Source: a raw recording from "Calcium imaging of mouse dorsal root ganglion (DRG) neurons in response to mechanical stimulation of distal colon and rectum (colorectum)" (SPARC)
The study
Mouse colorectum, spinal nerves and attached ganglia (T12 to S1) are kept alive ex vivo at 32–34°C. The authors stimulate the colorectum mechanically and chemically and image whole ganglia to find which sensory neurons respond and where they lie.

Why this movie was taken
It is one of many routine recordings across ganglia and mice, not chosen for what it shows. It films the T12 ganglion of mouse 20200825 (zymosan group; sex and age not given). VGLUT2 sensory neurons express GCaMP6f (brighter when calcium rises); widefield. Only a small share of a ganglion's neurons serve the colon. The stimulus, read from the file name, is probably graded distension (15 to 60 mmHg); onset times are not recorded. Left: fluorescence as deposited, reduced in size. Right: the same field, aligned, showing each spot's rise over baseline relative to its surroundings (black none, white 6%), lightly smoothed; it hides field-wide changes, and movement, focus shifts or debris can light it up. Rings or crescents there are probably dust. One frame in 7 of 1225 was kept (175), so brief events may be missed. No time stamps (complete recordings in this series last about 30 to 35 s); scale unknown.

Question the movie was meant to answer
Do any neurons in this ganglion change their calcium signal during the recording, and if so which, when and for how long?

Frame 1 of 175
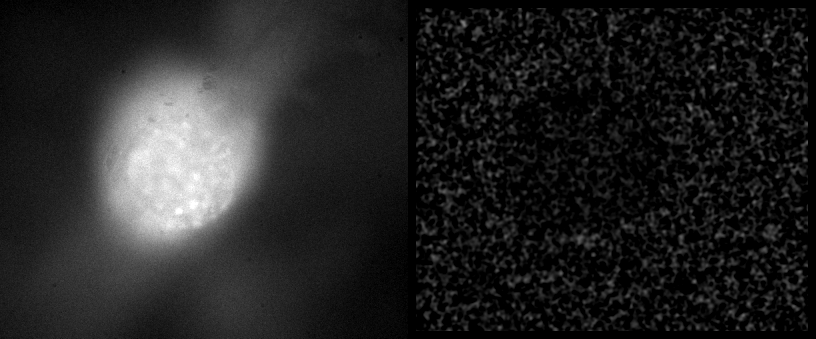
The T12 ganglion houses the cell bodies of sensory neurons, each sending one axon branch to the periphery and another into the spinal cord. Here it is a compact ovoid packed with GCaMP6f-expressing VGLUT2 somata, with dimmer nerve or root tissue leaving it at opposite ends. In the mouse, colonic afferents at this level are known to travel through the splanchnic nerves (PMC6288476). When the gut wall stretches, mechanosensitive channels in their endings depolarise the membrane, and spikes travel toward the cord and can invade the soma. There they open voltage-gated calcium channels, so GCaMP6f brightens within a fraction of a second and fades over roughly a second or more once firing stops. Distension, probably graded, tests which few somata receive that input; zymosan, an inflammatory agent, may have sensitised their endings.

At this moment no neuron stands out clearly as active. A few somata near one edge of the ganglion glow more strongly than their neighbours, but the rise-over-baseline map shows no rise on them, so their brightness probably reflects more indicator, higher resting calcium or better focus rather than a response. A faint, diffuse patch lies just beyond them at the margin; in this noisy opening frame it cannot be told apart from tissue movement. The noise is weaker over the ganglion because its stronger fluorescence makes relative fluctuations smaller, not because its neurons are inhibited.

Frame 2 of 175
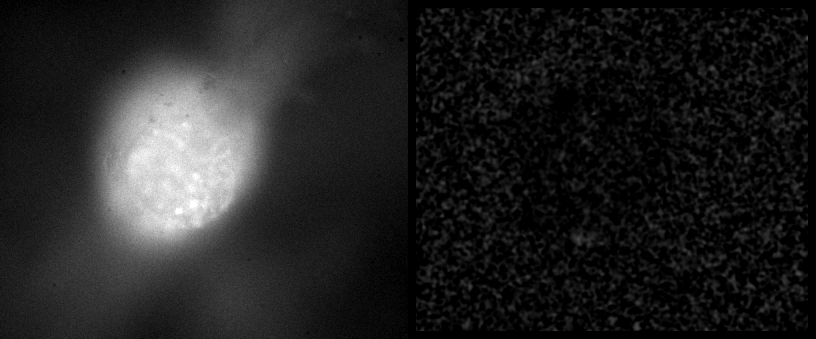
The ganglion stays at rest over this interval, with no soma showing a calcium rise that would mark a burst of spikes arriving from the colon. The brighter somata near the margin keep their glow and their pattern, which supports the earlier reading that they differ in indicator level, resting calcium or focus rather than in firing. A faint, diffuse patch at the ganglion's edge just beyond them is present in both frames. It has no clear cell outline and barely exceeds the noise, so it is more likely a slight tissue or focus shift than a neuron responding, though a weak signal from an out-of-focus cell cannot be excluded.

The map's speckle weakens everywhere, including outside the ganglion, so this is not a drop in neuronal activity. Either distension has not begun, or it has not yet recruited any visible T12 afferent; the frames cannot tell which.

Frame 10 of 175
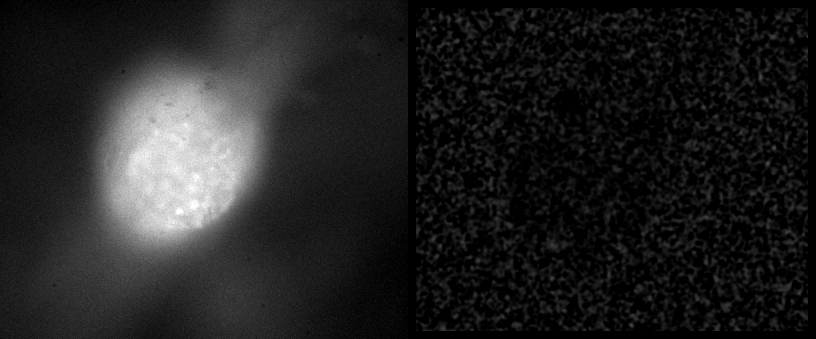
Most T12 somata stay quiet, but a weak calcium rise may be starting at the ganglion's margin. The diffuse patch seen at the outset fades by about frame 5. A separate rise then appears at frames 9 and 10, roughly three soma widths farther along the edge. The distance means these are two sources rather than one neuron drifting. A neuron beginning to receive spikes, blurred by overlying tissue, could produce the new rise, but the ganglion also shifts slightly over these frames, and its sloping edge would turn such a shift into a change of brightness.

The bright marginal somata keep their glow and pattern, as a stable difference in indicator, resting calcium or focus would predict. If the recording has the usual length, this interval lasts roughly one and a half seconds, sampled about every 0.2 s. Silence in the other neurons does not show that they are insensitive to stretch: the colon may still be undistended, or too few spikes may be reaching their somata to be detected.

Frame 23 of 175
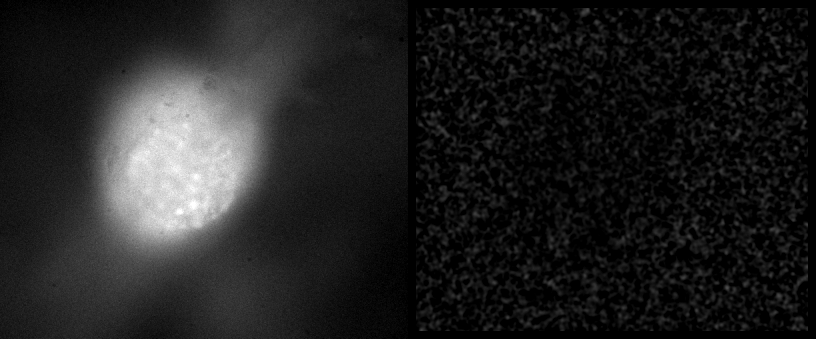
One site at the ganglion's margin holds a weak, sustained rise while the other T12 neurons remain at rest. The rise that began near frame 10 stays at the same place through frame 19, weakens around frames 20 to 22 and recovers slightly by 23, so it lasts over two seconds if the recording has the usual length. Low-rate spiking in a deep neuron, with each spike adding calcium before the last is fully cleared, would fit. Its persistence at one site weakens my earlier comparison with passing noise.

The signal is still diffuse and has no soma outline. The ganglion lies slightly displaced during this period, and a displaced edge could also brighten one stretch of margin, so firing is only a possibility. The bright marginal somata hold the same glow and pattern, giving no sign of changing firing.

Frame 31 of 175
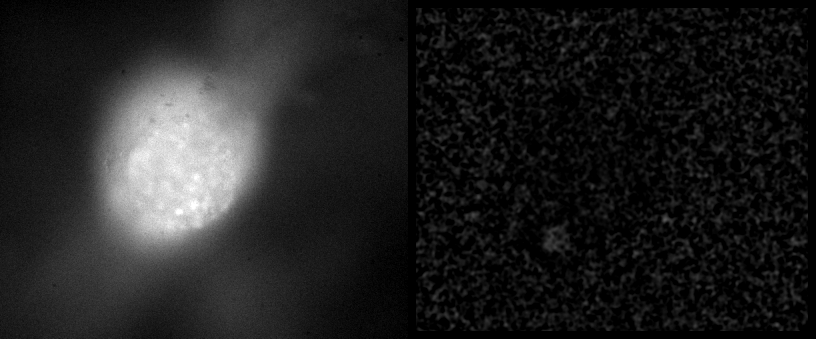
The neuron presumed to lie at the ganglion's margin has probably stepped up its firing. The weak rise already present there strengthens from about frame 24, peaks near frame 28 and stays compact through the current frame, at about twice its earlier level. A climb over roughly 0.8 s followed by a plateau, if the recording has the usual length, fits spikes arriving faster than soma calcium is cleared.

The raw fluorescence there rises by about 3% against its surroundings, too little to see by eye. The rise is rounded and about twice as wide as an in-focus soma, so the source probably lies out of the focal plane, its light diluted and blurred. A round patch suits a neuron better than a moving edge, which would brighten a strip, although a local focus shift is not excluded. The other T12 neurons stay quiet. Colonic stretch could drive this cell, but spontaneous firing could too, since stimulus onset is unknown.

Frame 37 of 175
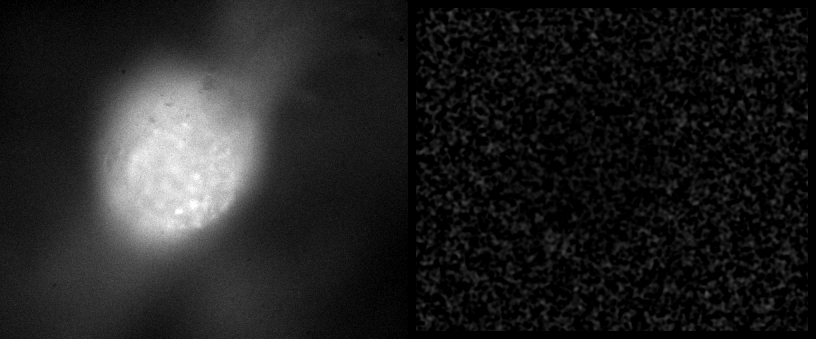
The presumed deep neuron at the ganglion's margin has probably slowed its firing and is clearing calcium. Its compact rise holds through frame 32, falls to about half by frame 34, recovers partly at 35 and 36, and is down to about a third of its peak at frame 37. With fewer spikes to open its channels, calcium pumps and uptake into the endoplasmic reticulum and mitochondria would lower soma calcium, and GCaMP6f would dim as calcium unbinds. The partial recovery suggests that a few more spikes arrived on the way down.

Counting its weak early phase from frame 10, this site has been raised for about five seconds if the recording has the usual length. That is long enough for a neuron following a held pressure, though a spontaneous bout or a slow local focus shift could look similar. No other T12 neuron joins in.

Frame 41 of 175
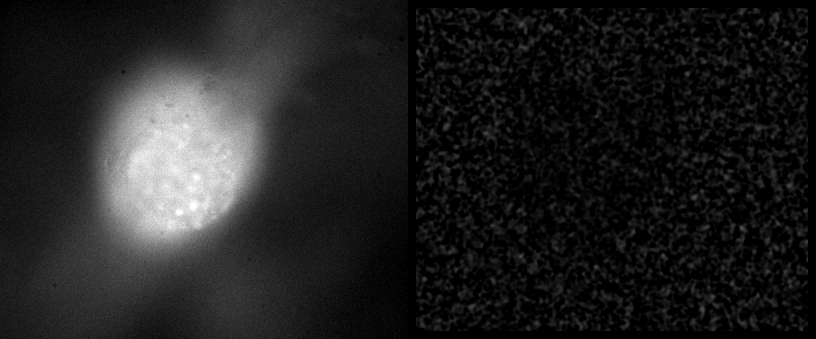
The presumed deep neuron at the ganglion's margin is close to its resting calcium level. Its rise reaches the speckle by frames 38 and 39. A faint hint returns at 40 and 41, which could be a little residual calcium or a few late spikes, but is no larger than the noise at the ganglion's edge. Pumps and internal stores would by now have removed most of the calcium.

No other T12 soma develops a lasting, cell-sized rise. The bright marginal neurons look slightly rounder and softer in the current frame, without a matching rise in the map, and the ganglion shifts a little at the same moment, so movement or focus is likelier than new firing. If the colon is being stretched now, it drives no detectable sustained firing here, but the pressure remains unknown.

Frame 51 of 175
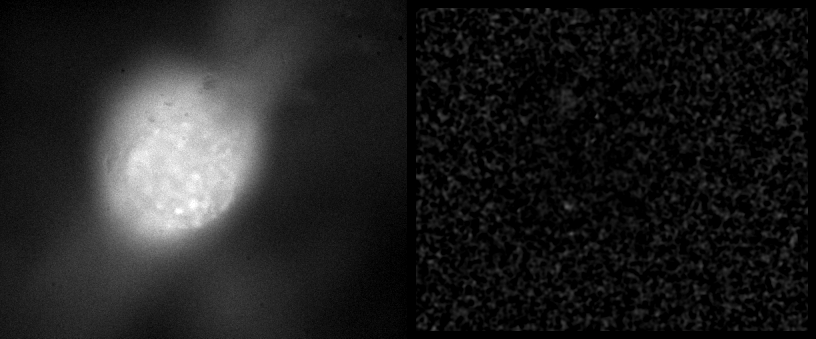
One soma inside the ganglion, beside the bright marginal neurons, has probably begun to fire. A compact rise appears there at frame 49, peaks at frame 50 and is still strong at 51. It coincides with a soma that can be seen in the raw fluorescence and matches it in size; that soma brightens by about 2%, too little to notice by eye. Spikes invading it and opening its calcium channels would do this within the 0.2 s or so between views. The ganglion jitters slightly during this interval, but the other in-focus somata do not brighten with it, which favours firing in this cell over movement.

A broader, fainter patch appears toward the opposite part of the ganglion in the current frame. It could be scattered light from a deep cell, but is too weak and brief so far to judge. A pinpoint that recurs from frame 43 is too small for a soma and is probably debris. The presumed deep neuron at the margin shows no clear renewed firing, and nothing yet suggests broad recruitment by colonic stretch.

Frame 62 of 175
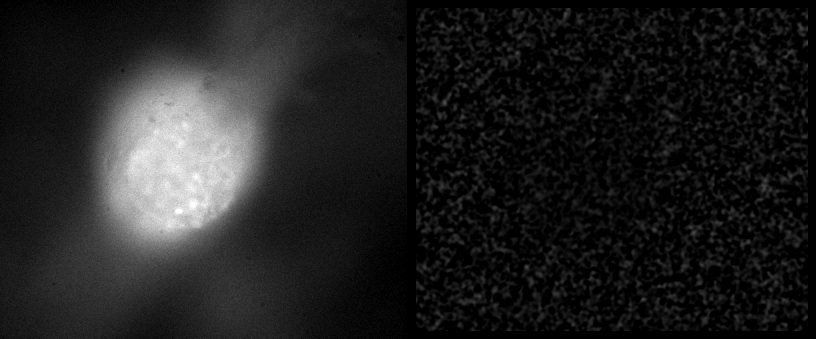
The soma beside the bright marginal neurons has probably stopped firing and cleared its calcium, and the T12 ganglion is quiet again. Its rise is still definite at frame 53, halved by 54 and close to the speckle by 55, so it lasted about a second if the recording has the usual length. A short spike train followed by calcium removal fits this course. Because the signal lies on a visible, in-focus soma while its neighbours stay unchanged, I would count it as a small response, though its cause is unknown.

The broader patch toward the opposite part of the ganglion lasts only about three frames, to frame 53, so a brief volley in a deep cell and slight tissue movement remain equally possible. The presumed deep neuron at the margin shows no second rise across these two seconds or so. If the colon is distended now, it is not driving detectable sustained firing here; subthreshold input or a few isolated spikes could still be missed.

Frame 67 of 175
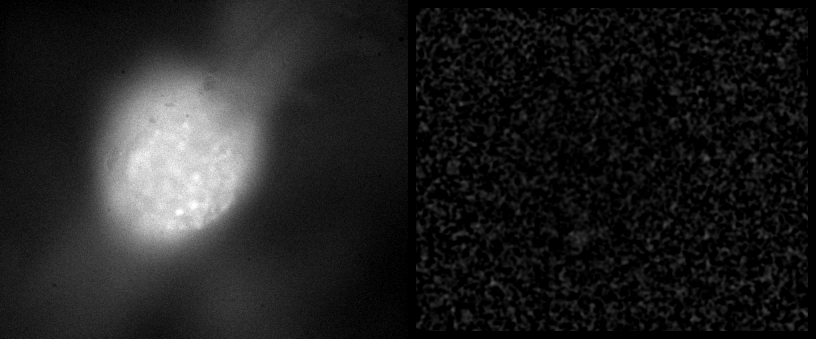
A weak rise at the ganglion's margin, beyond the bright somata, is more likely slight tissue movement than a neuron firing. It becomes noticeable by about frame 64 and strengthens to frame 67, about 0.6 s if the recording has the usual length. It lies roughly three soma widths from the neuron presumed active between frames 10 and 37, which stays at rest, and instead falls where the faint patch lay as the recording opened. Recurrence there could mean a second, repeatedly active cell.

However, the rise is stretched along the margin instead of rounded like a soma, and the ganglion slips slightly at about frames 66 and 67, as expected if a sloping edge moves through the field. The rise also stays only a little above the noise at the ganglion's edge. No other T12 neuron shows a sustained rise, so there is still no broad recruitment by colonic stretch.

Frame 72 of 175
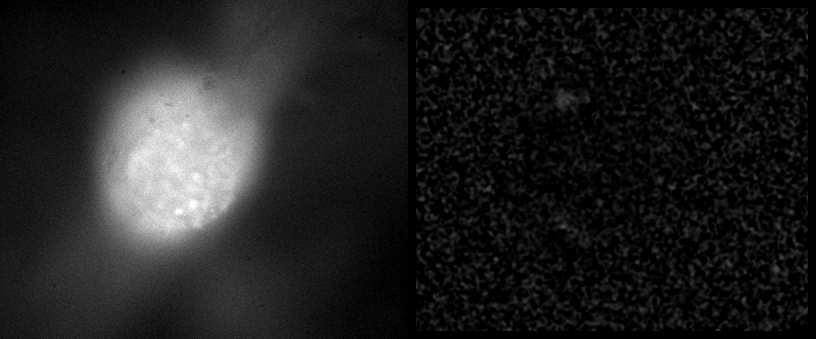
Two T12 sites have probably begun to respond almost together. One, in the part of the ganglion opposite the bright marginal somata, is barely hinted at in frame 70, compact by 71 and stronger at 72. The other, just inside the margin beside the bright somata, also rises between frames 70 and 71 and holds at 72. Both climb over about 0.4 s if the recording has the usual length, as expected when repeated spikes add calcium before the last is cleared. The opposite site is the place of the brief patch at frame 51, so the same deep cell may be active again.

The rises are low and blurred, and no soma visibly brightens, so deep sources are likelier than surface cells. A shared onset could come from a common input such as a pressure step, but tissue or focus movement could also link them, so persistence will matter. The edge patch from the previous interval fades meanwhile, separately from the new site beside it.

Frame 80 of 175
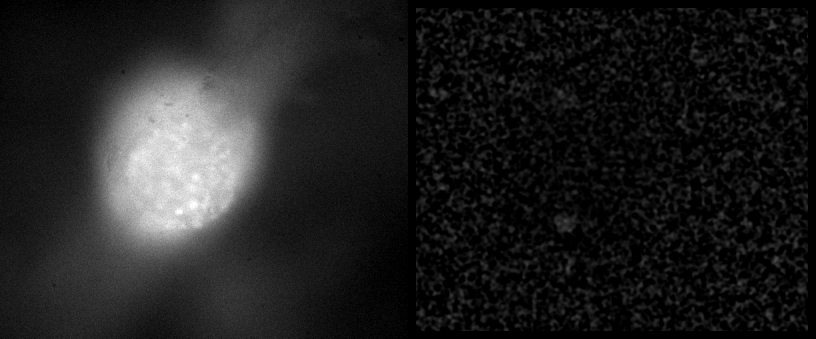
The neuron just inside the ganglion's margin, beside the bright somata, is probably firing unevenly. Its rise, present since frame 71, strengthens to a first peak at frame 75, drops to about a third of that at 77, and recovers by 79 and 80 at the same site. A pause between spike volleys would let calcium fall and then recover. The fall takes roughly 0.4 s if the recording has the usual length, which is quick but possible for a small signal; local jitter in tissue or focus could contribute. The fixed site and repeated recovery favour one neuron.

The candidate neuron in the opposite part of the ganglion declines from frame 73 and is near the speckle by 76 to 78, with a weak return at 80. A short volley followed by calcium clearance would fit. Although the two sites began together, only the one beside the bright somata stays active, so a single movement shared by the whole ganglion explains them less well. Neither can yet be tied to colonic stretch.

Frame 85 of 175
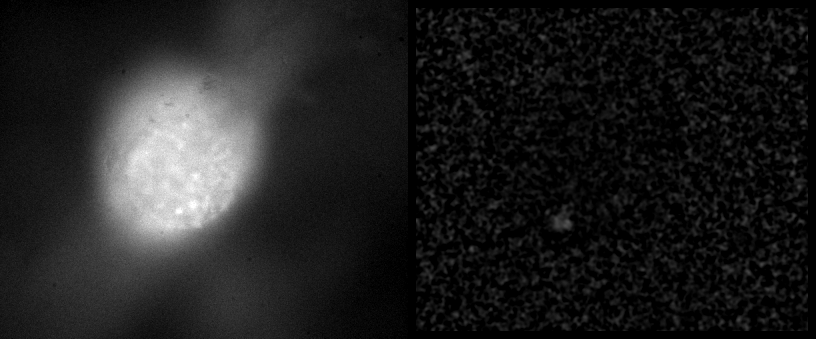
The neuron just inside the ganglion's margin, beside the bright somata, is probably firing in a sustained way and more strongly. Its rise holds steady at one site through frames 81 to 83, then steps up at 84 and 85, so that it has now been active for about two and a half seconds since frame 71, if the recording has the usual length, with one brief dip. Spikes arriving faster than calcium is cleared would hold such a plateau, and a higher rate would lift it.

The raw fluorescence here rises by about 2%, too little to see by eye, and the rise is rounded and wider than an in-focus soma, so the source is probably out of the focal plane. This persistence weakens the view that jitter explains the signal, although a slow local focus shift could still mimic it. The candidate in the opposite part of the ganglion falls back into the speckle by frame 85, so the two signals, which began together, now follow different courses. Colonic stretch remains an unproven driver.

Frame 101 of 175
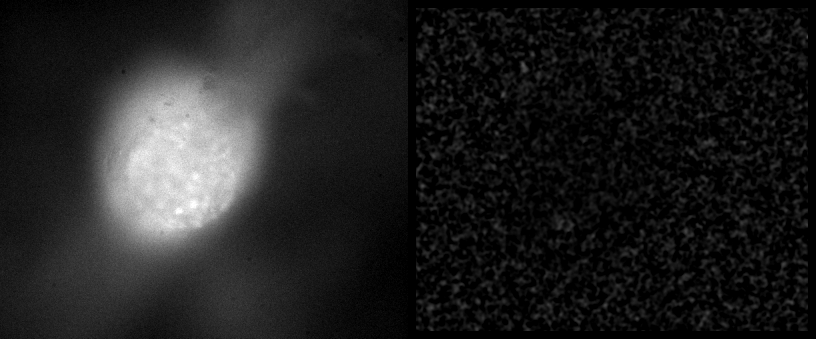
The neuron just inside the ganglion's margin, beside the bright somata, has probably ended its longest firing episode so far, then fired weakly once more. Its rise is strongest between frames 87 and 94, falls steadily from 95 and is near the speckle by 98. Counting from frame 71, the episode lasts about four and a half to five seconds, with a final fall of under a second, if the recording has the usual length. Steady spiking that balanced calcium entry against clearance, then stopped, fits this course. A smaller rise at the same site in frames 100 and 101 would suit a short late volley.

At its peak the raw fluorescence stands about 3% above its surroundings in a round patch twice as wide as an in-focus soma. The fixed site, round shape and orderly decline make this the best-supported response so far, though a slow local focus change could still mimic it. Ending after a few seconds would suit an adapting stretch afferent, falling pressure or a spontaneous burst. No other T12 neuron shows a lasting rise.

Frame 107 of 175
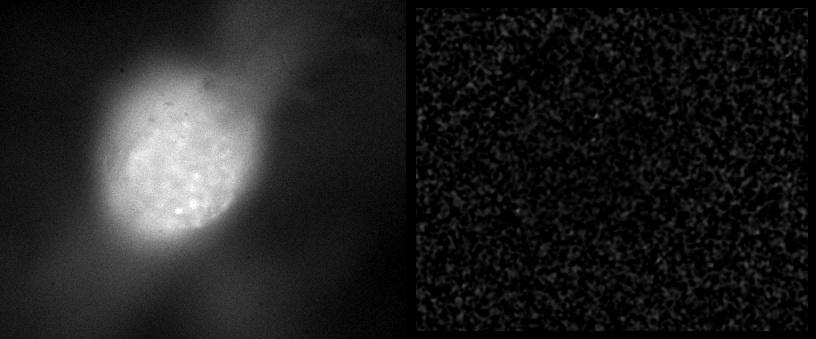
The neuron just inside the ganglion's margin has probably returned to its resting calcium level after its small late volley. Its rise is still present at frame 102, weaker at 103 and lost in the speckle by 104, where it stays through 107. A fall over about half a second, if the recording has the usual length, is what clearance after a few spikes would give.

The candidate in the opposite part of the ganglion shows a faint, brief rise at frames 102 to 104, gone by 106. It lies at the site active at frames 71 to 75, so a few spikes in the same cell are possible, but it is close to the noise. The presumed deep neuron at the edge stays quiet. A few pinpoints in frame 107 are too small for somata and coincide with a slight shift of the tissue, so movement explains them better than firing. If the colon is still stretched, its afferents here are silent, adapted or firing too sparsely to detect; the pressure remains unknown.

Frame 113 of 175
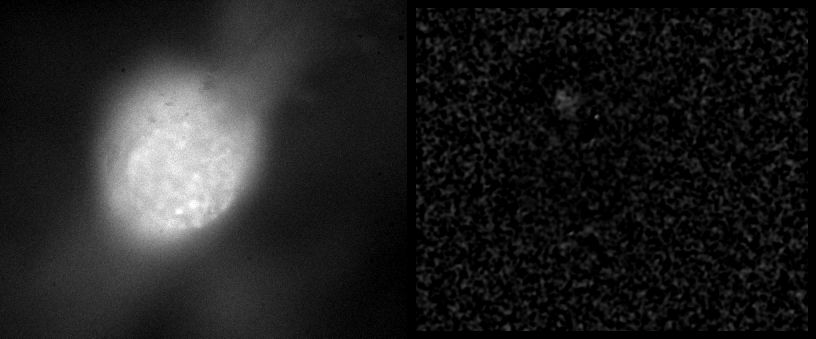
A neuron, or small group, in the part of the ganglion opposite the bright marginal somata has probably begun to fire. Its rise is faint at frame 108, becomes compact by 110 and stays at one site through 113, strongest at about 111 and 112. That is a climb of about half a second and then a plateau so far, if the recording has the usual length, as expected when spikes bring calcium in faster than it is cleared.

This is the site that rose at frames 71 to 75 and faintly at 102 to 104, so the same cell is probably active again, now more strongly. The raw fluorescence rises by about 2% in a blurred patch wider than an in-focus soma, too little to see by eye, so the source is probably deep. Surface specks lie close by, one matching a neighbouring pinpoint, so slight movement could contribute, although the rise is broader than a speck. The neuron beside the bright somata stays quiet, so this time the two sites are not active together. Colonic stretch remains an unproven driver.

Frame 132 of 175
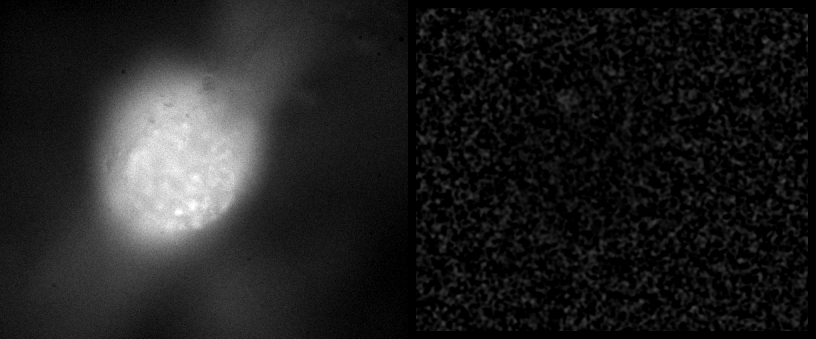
The neuron, or small group, opposite the bright marginal somata probably kept firing, slowed, then fired again. Its rise stays compact at one site through frame 121, so the plateau that began near frame 109 lasts about two and a half seconds if the recording has the usual length. It falls to roughly half by 123 and stays there to 126 without reaching rest, recovers at 127 to 129, and is still clearly present at 132. A lower spike rate followed by a second volley, arriving before calcium was cleared, would give this sequence.

Persistence at one site makes this the second well-supported candidate, after the neuron beside the bright somata. No soma visibly brightens and surface specks overlie the area, so small tissue movement could contribute. A faint patch at the ganglion's flank, strongest at 126 to 129 and gone by 132, accompanies slight brightening along other stretches of the margin, so movement is its likelier cause. Firing that waxes and wanes could reflect stretch or spontaneous activity.

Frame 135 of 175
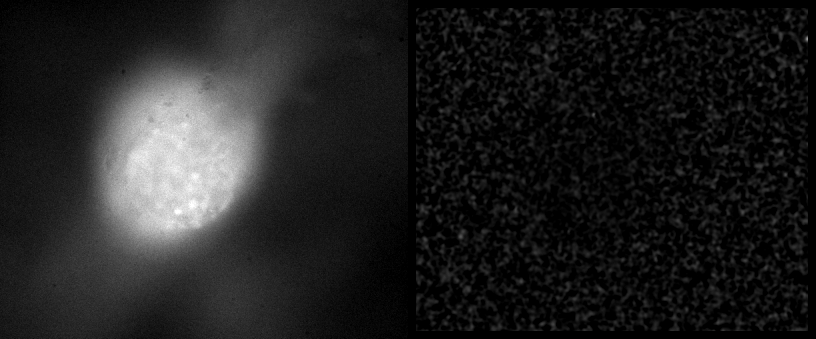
The neuron, or small group, opposite the bright marginal somata has probably stopped firing and finished clearing the calcium from its last, weaker volley. Its rise is still a faint, cell-sized patch at frame 132, thinner at 133 and indistinguishable from the speckle at 134 and 135, a loss over about 0.4 s if the recording has the usual length. Because the signal was already small, even ordinary calcium removal could take it below detection that quickly, so the speed alone does not argue against a neuron.

A pinpoint near the site persists as the patch disappears. It is too small for a soma and lies by the surface specks, which look slightly altered in the current frame, so a little movement or refocusing is probably occurring and could have hastened the patch's loss. The neuron beside the bright somata and the presumed deep marginal one stay quiet, leaving no detectable T12 response to any stretch now present.

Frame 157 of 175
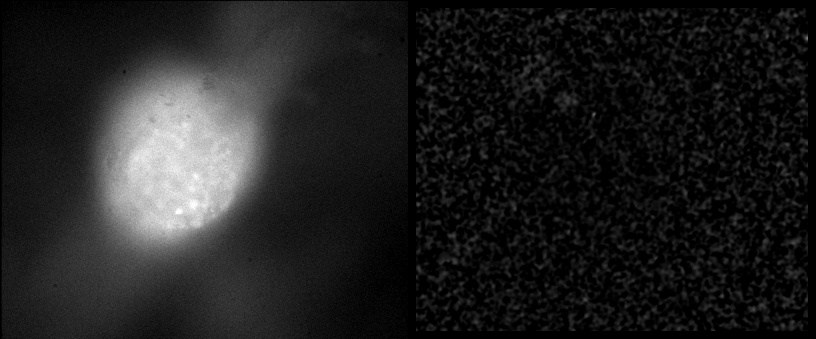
The neuron opposite the bright marginal somata is probably starting another weak volley. After brief flickers near frames 138 and 147, a compact rise builds at its earlier site from about frame 154 and is distinct in the current frame, a climb of roughly 0.6 s if the recording has the usual length. Renewed spikes would do this, though it reaches only about half the level of the cell's main episode and must persist to count.

A separate, broad and faint rise has lain at the ganglion's edge beyond it since about frame 140. It is wider than a soma and changes shape, and it appears as the ganglion comes to rest slightly displaced, with one flank brightening while the opposite one darkens. That is what a moved, sloping edge produces, so it is not a neuron firing. A small rise at the margin beyond the bright somata, at 137 to 140 and gone by 142, falls where the edge patch of frames 64 to 72 lay, so movement is again its likelier cause. Still no broad recruitment by colonic stretch is visible.

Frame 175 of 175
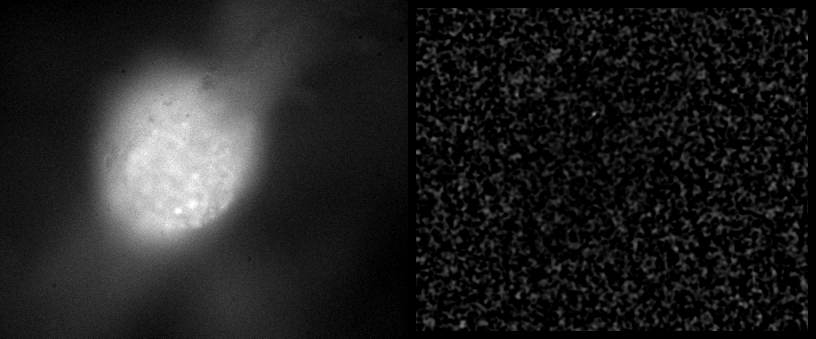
The T12 ganglion ends the recording quiet, after one last weak event. The compact rise opposite the bright somata peaks at frame 158 and is gone by about 161, so from frame 154 it lasted a little over a second if the recording has the usual length. A short volley followed by calcium clearance fits, and the site is the one active before, so I would count it as a weak recurrence. The broad rise at the ganglion's edge shifts shape and sinks towards the speckle, as slow tissue movement would predict. In frame 175 speckle strengthens everywhere, even outside the ganglion, so it reports noise, not recruitment.

Across the movie, the best candidates are the neuron beside the bright somata (about frames 71 to 97, with a small return at 100 to 102), the one opposite (71 to 75, 108 to 133 and 154 to 160), and the visible soma that brightened at 49 to 54. The marginal source at 10 to 37 is less certain. Small, mostly blurred rises fit cells firing for seconds, but cannot be tied to colonic distension, and no broad recruitment occurred.

